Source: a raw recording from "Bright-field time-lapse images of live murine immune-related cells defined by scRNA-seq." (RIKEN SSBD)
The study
Single live mouse cells were filmed in bright field, then isolated by an automated cell picker and profiled by single-cell RNA sequencing, which gave each cell its type. One set covers three cell lines; the other, which includes this movie, covers primary peripheral blood mononuclear cells (CD4+ T, CD8+ T and B cells).

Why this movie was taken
It is one of many recordings pairing a cell's images with its sequenced type, and was not chosen for any event. It follows one primary CD4+ T cell; several movies share this caption. Greyscale transmitted light, one focal plane, Nikon Ti2-E inverted microscope, 20x objective. There is no reporter: brightness is optical contrast and depends on focus. 30 frames, 1 min apart, 0 to 29 min; no clock or scale bar is visible in the frames shown. The field is a 32 x 32 µm crop, enlarged 4x (0.08 µm per pixel; original 0.32), with fixed contrast and no frames dropped or averaged. The crop appears re-centred on the cell, so travel cannot be read. No treatment or control is recorded; strain, medium, temperature and substrate are not given.

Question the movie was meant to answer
What do the outline, size and internal texture of a CD4+ T cell look like in bright field over 29 min, and do they change?

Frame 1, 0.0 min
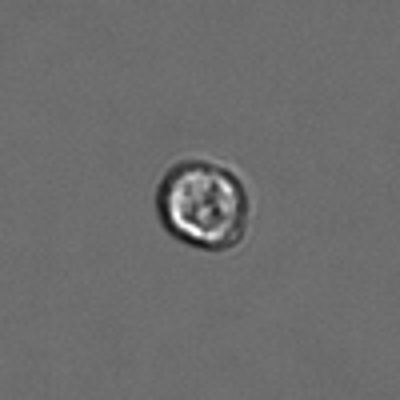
This CD4+ T cell looks like a small, resting lymphocyte, compact and only slightly oval, about 8 by 7 µm including its dark edge. In such cells generally, a nucleus rich in condensed chromatin fills most of the volume, and a thin shell of cytoplasm holds the few mitochondria, the centrosome and a small Golgi. Beneath the membrane, an actomyosin cortex keeps the cell round under tension. When chemokines or adhesive ligands locally reorganise that cortex, a T cell can polarise within minutes, with an actin-rich front and a rear uropod; antigen-driven growth takes many hours.

The mottled interior is probably mostly nucleus, with dark and light patches that may reflect chromatin clumps or overlying organelles; unlabelled contrast at one focal plane cannot separate these. The long axis runs through a blunt corner at the end of one flattened flank, where the rim widens around a small granular spot. This is probably a pocket of cytoplasm beside an off-centre nucleus, perhaps holding organelles near the centrosome, or else an early protrusion. No lamellipodium, extended uropod or detached bleb is visible, and the edge looks intact. With no stimulus recorded, the movie asks whether this cell holds its shape or spontaneously remodels its cortex over half an hour.

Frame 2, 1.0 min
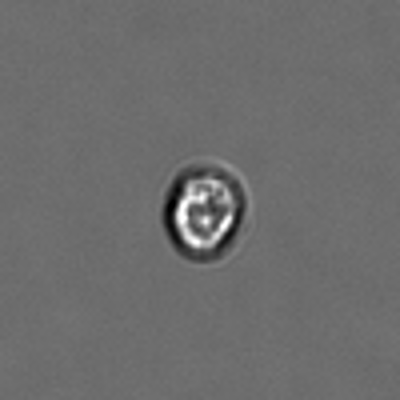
Within one minute the T cell has lost its blunt corner and become a smooth oval, about 8 by 7 µm. It is no longer than before: the same modest elongation now runs about 20 to 30 degrees away from the old corner, and the projected area is only about 5% smaller. That favours turning, or redistribution of existing volume, over swelling or growth. The cortex may have changed its balance of tension, tightening over the corner while the new poles yield; T cells are known to reshape this fast. Rolling of an already uneven cell could give the same outline, and the loose match of internal patches between frames leaves that open.

The granular spot is no longer distinct. The bright interior instead tapers toward one end, where a broad, smooth, greyer margin may be cytoplasm capping an off-centre nucleus. A notch indents the interior near the opposite end, perhaps a fold in the nucleus or an organelle pressed against it. The sharper contrast may partly reflect focus, so chromatin change cannot be inferred. With no thin lamellipodium or narrow uropod, this is an oval cell without a clear front and rear.

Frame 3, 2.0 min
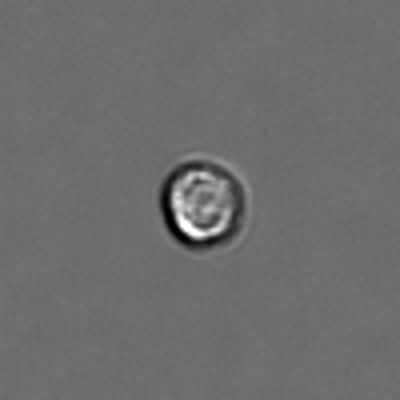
The T cell has pulled in toward round: its long axis shortens from nearly 8 to a little over 7 µm while its width stays near 7 µm. The oval of the previous minute therefore did not mature into a stable front and rear. Cortical tension has probably evened out, drawing the poles in. Projected area falls by only about 5%, close to what a small focus change could produce, so the cell may have become slightly taller or tipped its long axis out of the focal plane; there is no sign that it lost volume.

The broad grey cap at the tapered pole has narrowed, and the interior now fills that end more bluntly. A wider, slightly indented margin remains along one flank, perhaps cytoplasm beside an off-centre nucleus. The notch has given way to a finer pattern of curved patches. Such a rearrangement within a minute fits the nucleus or whole cell turning, or a focus shift, better than remodelled chromatin. No lamellipodium or uropod has formed.

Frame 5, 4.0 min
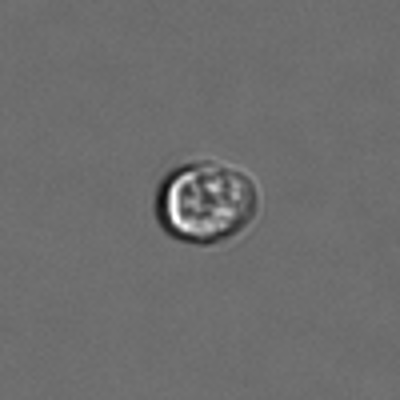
The T cell stays compact for the first minute, about 7.3 by 7 µm and close to round at 3 min, then abruptly pushes out one side to become an oval about 8.2 by 6.9 µm. Its smooth, grey, blunt bulge meets the cell body at a shallow shoulder on each flank, while the opposite side stays evenly rounded. This local shape suggests that the cortex there yielded or assembled actin, and cytoplasm moved in ahead of the nucleus. It could be a broad pseudopod or an early bleb-like protrusion.

Projected area rises by about a tenth at most in that minute, still too fast for growth; the cell has probably flattened slightly, or its long axis has tipped into the focal plane. Unlike the oval at 1 min, this outline has a distinct local bulge, which makes real cortical remodelling more plausible, though rolling remains possible. The interior's few bright spots give way to broader mottling, consistent with a turned or spread nucleus, or with refocusing.

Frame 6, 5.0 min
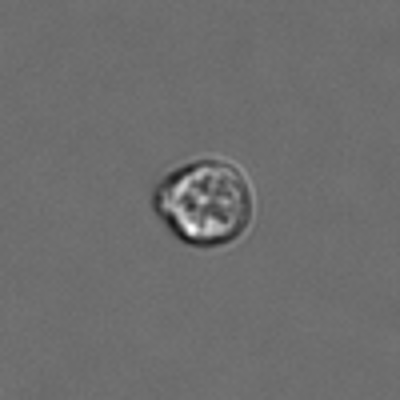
The T cell has reversed its asymmetry. The broad bulge has relaxed into a smooth, round contour, while the opposite, previously even pole now ends in a small knob about 2 µm wide that projects roughly 1 µm. The flanks straighten toward the knob, and one is slightly pinched at its base, giving a teardrop about 8 by 7 µm. Actomyosin has probably contracted around that pole and squeezed cytoplasm into the knob ahead of the bulky nucleus.

The knob has granular contents, which fits organelle-containing cytoplasm better than a fresh bleb, usually clear at first. It could be an early uropod, where migrating T cells collect their centrosome and mitochondria, with the rounded side as the front. Travel cannot be read, so that polarity is a guess. The knob also recalls the granular corner at 0 min, so rolling may have brought an existing pocket back into profile. Projected area changes little, consistent with redistribution rather than growth.

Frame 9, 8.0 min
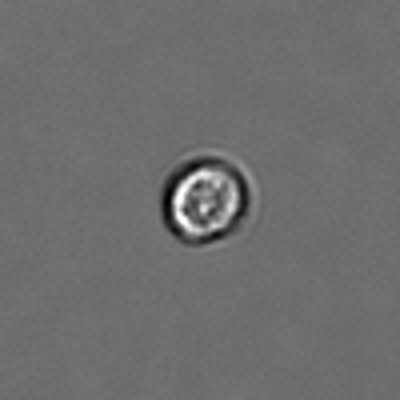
The T cell has taken the knob back in and returned to a compact, slightly oval form, so the pole set up at 5 min did not hold. Most of the retraction happens within the first minute, leaving only a small point at 6 min. By 7 min a broad, smooth grey cap occupies that side, and the opposite shoulder shows a granular corner; both are gone by 8 min, when the cell measures roughly 7.5 by 7.1 µm. Cortical contraction probably shifts from place to place, moving cytoplasm around the stiffer nucleus without locking in one axis. This weakens the uropod reading, although rolling could also hide a persistent knob.

The projected area is now only about 5% smaller than at 5 min. Together with the thicker dark rim and bright inner ring, this could mean a slightly taller, rounder cell that refracts more strongly, but a focus shift would thicken the rim in the same way. The finer central mottling therefore says little about chromatin. The continuous edge gives no sign of rupture.

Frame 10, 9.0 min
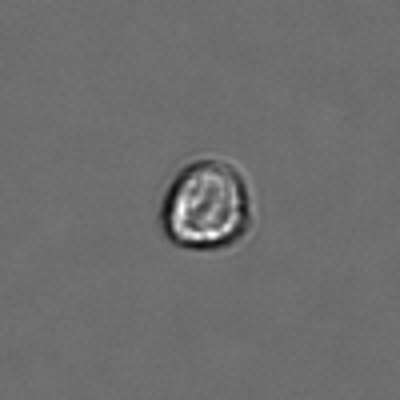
The T cell breaks its compact symmetry again within a minute, becoming a rounded dome with one tapered pole and a broad, flattened base. It is now about 7.3 µm from pole to base and 7.1 µm across. Projected area rises only slightly, so the cell has mainly redistributed its contents. Uneven cortical tension could do this, with the flanks drawing in toward one pole while the nucleus and most of the volume settle toward the base.

At the tapered pole the dark rim thins and turns grey and slightly granular, and the bright inner ring fades, while that ring stays strong along the base. This fits a thinner, cytoplasm-rich cap there, though a tilted cell would also brighten unevenly. Inside, the fine central spots give way to curved bands, as expected if the nucleus turned or deformed, but refocusing could contribute. The tapered pole has no neck or spread lamella, so neither a uropod nor a leading edge is established.

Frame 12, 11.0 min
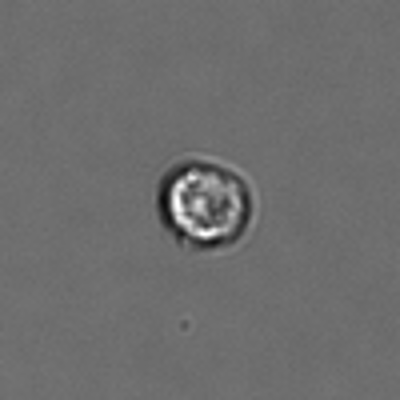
The T cell gives up the dome's taper by 10 min, contracting into a compact form about 6.9 µm across with blunt corners. It then broadens to roughly 7.5 by 7.2 µm at 11 min, still nearly round. Cortical tension probably rises and then relaxes, leaving the cell first taller and then slightly flatter. The heavier rim and bright inner ring at 10 min fit a taller cell, but could also come from refocusing. Even then one corner is not fully drawn in: a thin, pale grey wedge less than 1 µm deep lies outside the dark rim, probably a membrane fold or thin protrusion, and it is gone a minute later.

At 11 min the margin carries something new: a fine point less than 1 µm long, beside a short break in the dark rim. This is probably a small membrane projection, such as a filopodium-like spike or a retraction fibre where the cell touches the substrate. A particle stuck to the surface could look similar, and one of about that size floats free near the cell in the same frame. The point is much narrower than the 5 min knob, so it does not revive the uropod reading.

A small ringed spot near the centre at 10 min is gone a minute later, so it may be a vesicle, a nuclear feature or a focus effect.

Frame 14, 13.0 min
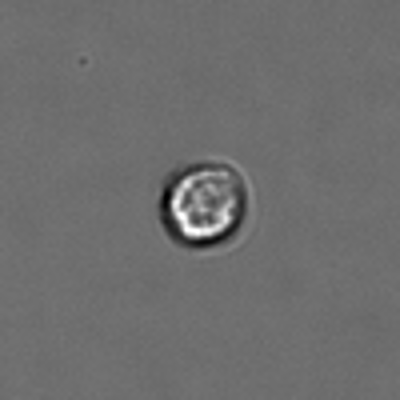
The T cell briefly roughens and becomes angular, then recovers a smooth, nearly round outline within a minute. At 12 min a granular, ragged corner appears on one shoulder while the opposite side bulges to a blunt angle, giving a cell about 7.4 by 6.7 µm. By 13 min both have flattened into a contour about 7 µm across. The cortex probably slackened locally, letting small membrane folds or a cytoplasmic pocket stand out, and then retightened.

A fine point like the one at 11 min is still visible at 12 min, but roughly an eighth of a turn around the margin and close to the ragged corner. If it is the same structure, the cell has turned, or the projection has shifted along its surface; a new spike replacing the old one is also possible. By 13 min no distinct point remains, so it has retracted, detached or rotated out of profile.

A smooth grey margin at one shoulder may again be cytoplasm beside the nucleus. No stable front or rear has formed.

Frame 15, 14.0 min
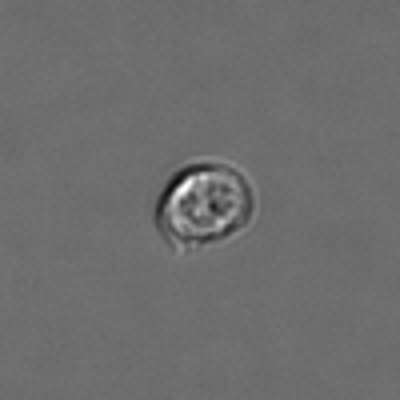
The T cell leaves its rounded state and extends a thin membrane process from one end, its most delicate protrusion so far. The body lengthens from about 7 µm across to an oval of roughly 7.8 by 6.5 µm. At one pole the outer rim peels away from the bright interior and runs about 1 µm past the body as a tapering, pale-tipped flap, with a smaller nub beside it. The organelle-poor gap between rim and interior suggests a fold of membrane and cortex with little cytoplasm, unlike the granular knob at 5 min. It could be an actin-driven ruffle, or a tail or retraction fibre still stuck to the substrate as the body pulls away; without travel, front and rear cannot be assigned.

The rim thins and the inner ring dims around much of the cell, while projected area rises only slightly. This fits a flatter cell, though refocusing would look similar, so the sharper dark patches inside, probably nuclear or overlying organelles, do not show chromatin change.

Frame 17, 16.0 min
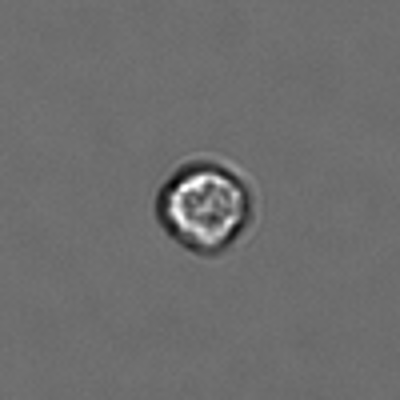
The T cell takes its thin membrane process back within a minute and is a smooth oval of about 7.4 by 6.6 µm at 15 min. By 16 min it has broadened across its short axis to roughly 7.5 µm each way, with blunt corners and one tapered pole. Projected area jumps by about a seventh in that minute, the largest change so far and far too fast for growth, so the cell has probably flattened, tipped or shifted in focus. Cortical tension probably first drew the loose membrane in, then relaxed unevenly so that cytoplasm filled the new corner. The clean retraction weakens the idea of a firmly anchored tail or retraction fibre and better suits a short-lived ruffle, though a process that detached or moved out of focus would also vanish.

The heavy rim and bright inner ring return at 15 min, as in earlier compact phases, but they persist as the outline widens. Ring brightness therefore is not a reliable readout of cell height here; focus probably contributes. A grey pocket beside the tapered pole, near where the process had been, may be cytoplasm or folded membrane. The cell still has no lasting front and rear.

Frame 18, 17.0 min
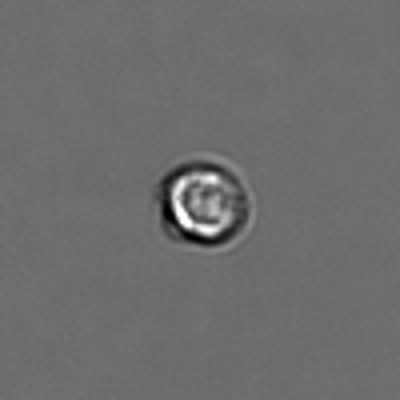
The T cell draws its body into a rounder shape, about 7 µm across, while a thin-walled, pale pocket stands out from one flank. The pocket is roughly 1.5 µm wide, projects a little under 1 µm, and lies close to the grey pocket seen beside the tapered pole at 16 min. That pole has meanwhile rounded off, so cortical contraction may have pressed fluid or slack membrane outward at a weaker spot. Its clear contents and faint edge suit a small bleb or membrane fold better than the granular, organelle-containing knob at 5 min. A ruffle, or a pocket turned into profile, remains possible.

A fine point also appears farther along the same side, probably a short membrane spike. On the opposite side the bright inner ring breaks up into granular patches, perhaps organelle-bearing cytoplasm beside an off-centre nucleus. A dark arc now frames the central texture and could be the nuclear edge, but rotation or refocusing could produce it too.

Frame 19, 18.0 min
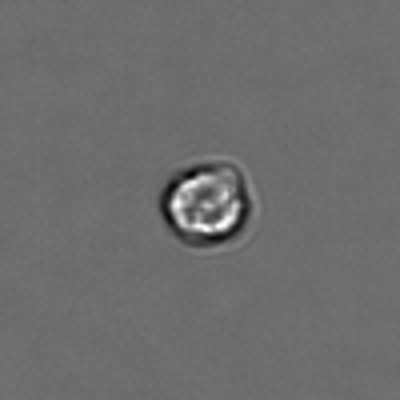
The T cell has taken its pale pocket back in and now fills out a blunt corner on nearly the opposite side, giving a body about 7.2 by 6.7 µm with little change in projected area. As with earlier protrusions, the pocket lasted no more than a couple of minutes. That suits a small bleb whose cortex reassembled and contracted, or a fold that flattened. A smooth grey margin remains near its site and may be the last of it.

The new corner lies close to where granular patches interrupted the inner ring at 17 min. It is about 2 µm wide and mottled grey, and the bright ring curves inward around it. Cytoplasm beside an off-centre nucleus has probably been pushed into a locally slack stretch of cortex, though a small turn could bring the same pocket into profile. The corner has no neck, so it is not yet a uropod.

The dark central arc has dissolved into separate blotches around a bright spot, which weakens its reading as a stable nuclear edge.

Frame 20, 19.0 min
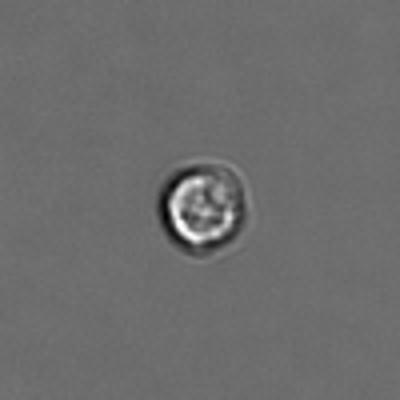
The T cell keeps its cytoplasm-rich side for a second minute but rounds it out: the blunt corner relaxes into a broad, evenly curved shoulder filled with grey, granular material. The bright inner ring now opens widely there, and a dark curved band separates a pale patch, a little over 1 µm across, from the rest of the interior. Cortical tension has probably evened out along this flank, letting cytoplasm and organelles spread beside an off-centre nucleus. The dark band could be a nuclear edge or fold, though focus could also produce it.

On roughly the opposite side, the smooth grey margin left near the former pocket now swells into a shallow, blunt nub, and the inner ring comes to a point beneath it. The pocket may therefore not have been fully absorbed at 18 min, or the cortex there may be weak and yielding again. The body lengthens along this direction, from about 6.7 to 7.4 µm at unchanged width, which fits slight flattening or tilting better than growth. Neither end has become a neck or a thin lamella.

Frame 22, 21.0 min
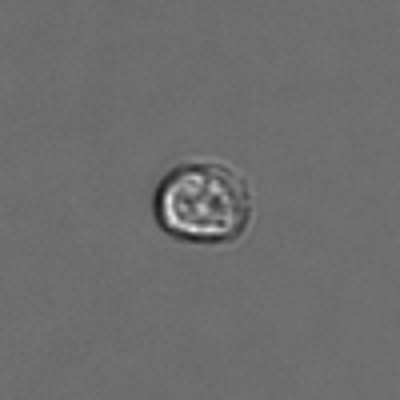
The T cell has absorbed the blunt nub and, on its cytoplasm-rich side, pushes the margin out into a broad crescent. At 20 min the nub is gone and the body is about 7.4 by 7.1 µm, with a thin rim and a granular interior reaching that side. By 21 min it is an oval of roughly 7.8 by 6.7 µm, and a pale, organelle-poor band about 1 µm wide separates the bright interior from a faint, beaded edge. Projected area rises by no more than about 5%, so volume has mainly been redistributed, probably by the flanks contracting while this cortex yields.

The inner contour and the outer edge run side by side, which suits either a broad, shallow bleb lifted off the old cortex or a thin actin-driven pseudopod with a ruffled margin. The nucleus probably stays behind in the D-shaped bright interior.

The crescent is a real change of outline, but this side's thin rim and dim ring are not new: both have been weaker here in nearly every frame since the start. That steady difference is at least partly optical, so it gives no evidence that polarity began at 18 min. The cell also bulged on this side at 4 min, so a softer sector is possible, though rolling or tilt could contribute and travel cannot be read.

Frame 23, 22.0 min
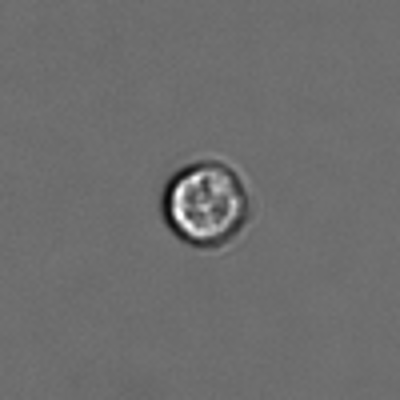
The T cell has drawn its broad crescent back in within a minute and is nearly round again, about 7.1 µm across, with projected area unchanged or lower by less than a tenth. The pole shortened while the flanks widened, so cytoplasm has probably flowed back into the body as cortex reassembled and contracted beneath the crescent's membrane. That suits a shallow bleb, although a weakly attached pseudopod could retract as fast. The crescent therefore did not mature into a lasting front or rear.

Some asymmetry remains. The rim on the former crescent side is thinner and greyer, as it usually is in this cell, with a slight blunt angle, and a very faint arc lies just outside it. This could be a thin remnant of membrane lying out of focus, or only a diffraction halo.

The bright inner ring has closed across most of that side, and the interior now shows dark patches around a bright centre. They resemble chromatin blocks, but rotation or refocusing could also produce the new pattern.

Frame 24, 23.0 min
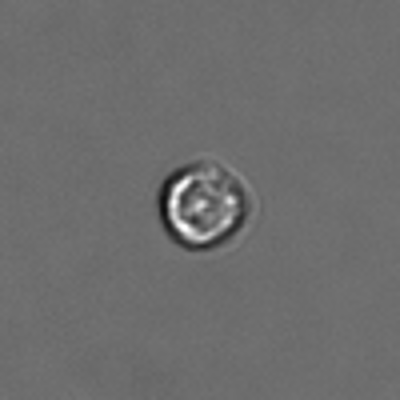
The T cell loosens again on and beside its former crescent side, where the bright inner ring opens over about a third of the circumference and grey, granular material reaches the margin. Next to this sector the rim fades into a blunt corner, and the cell measures about 6.9 by 7.4 µm, with projected area up by less than a tenth. Cytoplasm and organelles have probably moved into a slacker stretch of cortex beside an off-centre nucleus, while the opposite side stays smooth and tightly curved. A small turn could also bring that pocket into profile.

The faint outer arc seen at 22 min is now clearer and stands off the dark rim at a shallow angle, enclosing a thin grey wedge. This favours a thin membrane fold or flattened protrusion over a simple halo. The crescent may therefore not have been fully retracted, and some persistent asymmetry is again plausible.

A bright spot under 1 µm across, just inside the margin, may be a vesicle or a focused fragment of the ring.

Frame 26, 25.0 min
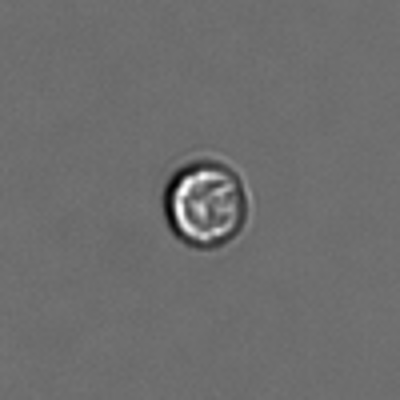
The T cell changes the place where its margin looks slack and cytoplasm-rich, then tightens into a smooth contour. By 24 min the granular sector has largely closed, while a broad, smooth grey lobe fills another flank, roughly a quarter to a third of a turn away and on the far side of the thin wedge seen at 23 min. The bright interior flattens beneath the lobe, and a small notch marks where it joins the body. One weak stretch of cortex may have tightened as the next gave way, squeezing cytoplasm sideways, although a turn of the whole cell could carry the same pocket there.

By 25 min the lobe and notch are gone, leaving a nearly round cell about 7 µm across. The faint outer arc now hugs the rim, so any membrane fold has flattened and the remainder may be a halo. This again weakens the case for lasting polarity.

A bright patch in the interior keeps its place from 24 to 25 min, so the lobe probably disappeared without a large roll in that minute. Branching bright bands and a dark wedge now cross the interior, perhaps nuclear folds or overlying organelles, but refocusing could produce them.

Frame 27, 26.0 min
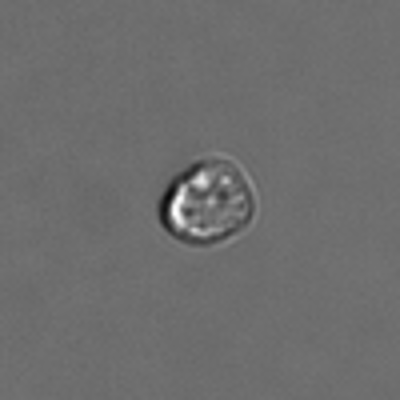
The T cell loosens again within a minute, changing from nearly round to a blunt, rounded triangle about 7.6 by 7.0 µm. Most of the change lies on the side where the crescent formed and nearby slack regions appeared: the cortex there has probably yielded, letting cytoplasm and organelles spread into a broad, grey, granular sector. A shallow dent on one flank lies where this sector meets the rest of the cell, perhaps a local band of contraction. Projected area rises by less than a tenth, consistent with slight flattening or tilting rather than growth.

The outline has now bulged several times on roughly this side, so a persistent weak sector is possible, though rolling could mimic it. The heavier rim and brighter inner ring opposite do not add to that case: they have faced the same way in nearly every frame, whatever the cell's shape, so they are probably partly optical. The faint outer arc now follows the new contour closely, which favours a halo over a separate membrane fold.

Discrete bright and dark spots replace the branching bands inside. They may be vesicles, other organelles or chromatin patches, and refocusing could contribute. There is still no narrow uropod or thin lamellipodium.

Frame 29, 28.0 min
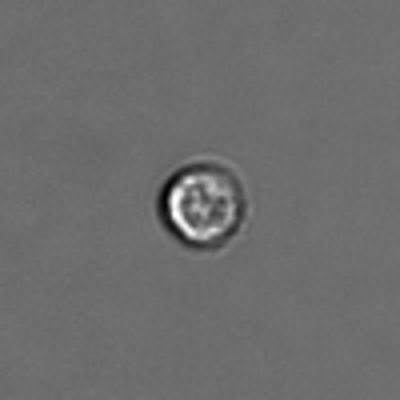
The T cell has pulled its slack, granular sector back in and rounded up, so the blunt triangle of 26 min lasted no longer than earlier shapes. Most of this happens in the first minute: at 27 min it is a compact oval of about 7.2 by 6.6 µm, with a beaded margin and a small notch on the former slack side. This may be membrane folding as the cortex contracts beneath it. By 28 min that edge is smoother and the cell is about 7.1 µm across, with only a slight blunt corner.

The bright inner ring has nearly closed around a mottled centre. A bright patch flanked by dark ones seems to persist from 27 to 28 min, favouring cortical tightening over a large roll during that minute. The patches may be chromatin or overlying organelles.

The opposite side keeps its heavier rim even after rounding, so part of the contrast I linked to a weak sector may be optical.

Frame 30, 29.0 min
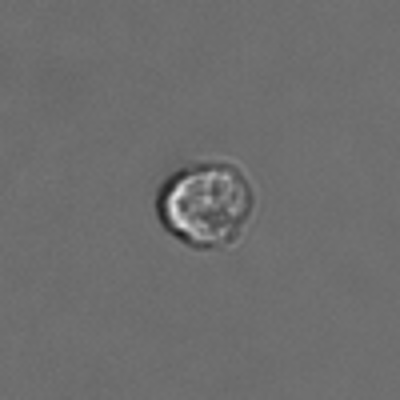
The T cell ends the movie by loosening again on its slack side. In one minute it goes from nearly round to a blunt, D-shaped oval about 7.7 by 7.0 µm, with projected area up by less than a tenth. The cortex there has probably yielded, letting cytoplasm spread into a broad, thin-rimmed cap in which a dark band sets off a pale strip about 1 µm wide. At the cap's edge, a granular nub under 1 µm across interrupts the rim, perhaps a small bleb, membrane fold or organelle-bearing pocket. Shallow dents mark both ends of the heavier opposite rim; the heaviness itself is a near-constant of the movie and does not show stronger contraction.

The outline has bulged toward roughly this side repeatedly, at 4 min and more often since about 18 min, so a persistent weak sector remains plausible. Tilt or rolling could mimic it, and the thin rim there dates from the first frame and is probably partly optical. The finer interior mottling may again be refocusing, since contrast is lowest in this frame. Over 29 min the cell has repeatedly changed shape without clear net growth, rupture or a lasting front and rear, which fits a viable lymphocyte with an active cortex.

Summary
A small lymphocyte holds its shape by balancing a contractile actomyosin cortex against internal pressure and a bulky nucleus; where the cortex yields or assembles actin, cytoplasm can bulge within a minute. This CD4+ T cell repeatedly deformed and recovered. It was slightly oval at 0 and 1 min, rounded by 2 min, bulged at 4 min, formed a granular knob at 5 min and was compact by 8 min. A dome at 9 min, a fine point at 11 to 12 min and a thin flap at 14 min were also brief, and the largest one-minute broadening came at 16 min. A pale pocket appeared at 17 min. Later bulges fell mostly on one side, including a crescent at 21 min that retracted by 22 min, a granular sector at 26 min and a thin-rimmed cap at 29 min. Cortical tension probably shifted from place to place, redistributing cytoplasm, but rolling or tilting could explain some changes. No lasting front and rear, division or rupture appeared.

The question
The movie partly answers it. The cell is a compact lymphocyte about 7 µm across, usually 6.6 to 8.2 µm along either axis, with a dark rim, bright inner ring and mottled interior. Its outline clearly changes: compare the compact cell at 8 and 22 min with the teardrop at 5 min, the flap at 14 min and the D-shape at 29 min. Projected area fluctuates, by up to about 15% in one minute, without net growth; larger outlines tend to have lower contrast, which fits either flattening or refocusing, and volume cannot be measured. Texture changes almost completely within a minute: at fixed orientation, neighbouring frames resemble each other no more on average than frames 15 min apart, so focus, rotation and organelle movement cannot be separated. One cell cannot show which features distinguish CD4+ T cells.

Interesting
First, protrusions mostly last one or two frames without establishing polarity. A CD8+ T cell from the same study shows long tails and ruffled edges, so such polarity would have been visible here. This could be spontaneous cortical activity in a weakly adherent cell; confidence in the shape changes is high, in the cause low. Faster 3D imaging of F-actin and myosin, with blebbistatin or an Arp2/3 inhibitor, would test it.

Second, a granular corner at 0 min and a granular nub at 29 min occupy similar positions, on the side that often bulges late. They could mark a lasting organelle pocket near the centrosome, or a weak cortical sector; confidence is low, because the pocket is not continuously visible. That side's thin rim is no support, since it faces the same way in nearly every frame from the start and is probably partly optical. Labelled centrosomes, mitochondria and ezrin would test this.

Third, some protrusions are granular (5 min) and others pale (17 and 21 min), suggesting that cytoplasmic displacement and blebs or ruffles coexist. Confidence is low. In Arp3-depleted mouse cytotoxic T cells, blebs grow in about 19 s and retract in about 32 s, and control cells did not bleb (PMC7028084); a bleb could thus come and go between these frames, and ruffles or folds remain as likely. Membrane and actin labels, filmed every few seconds, would show whether pale ones initially lack cortex.

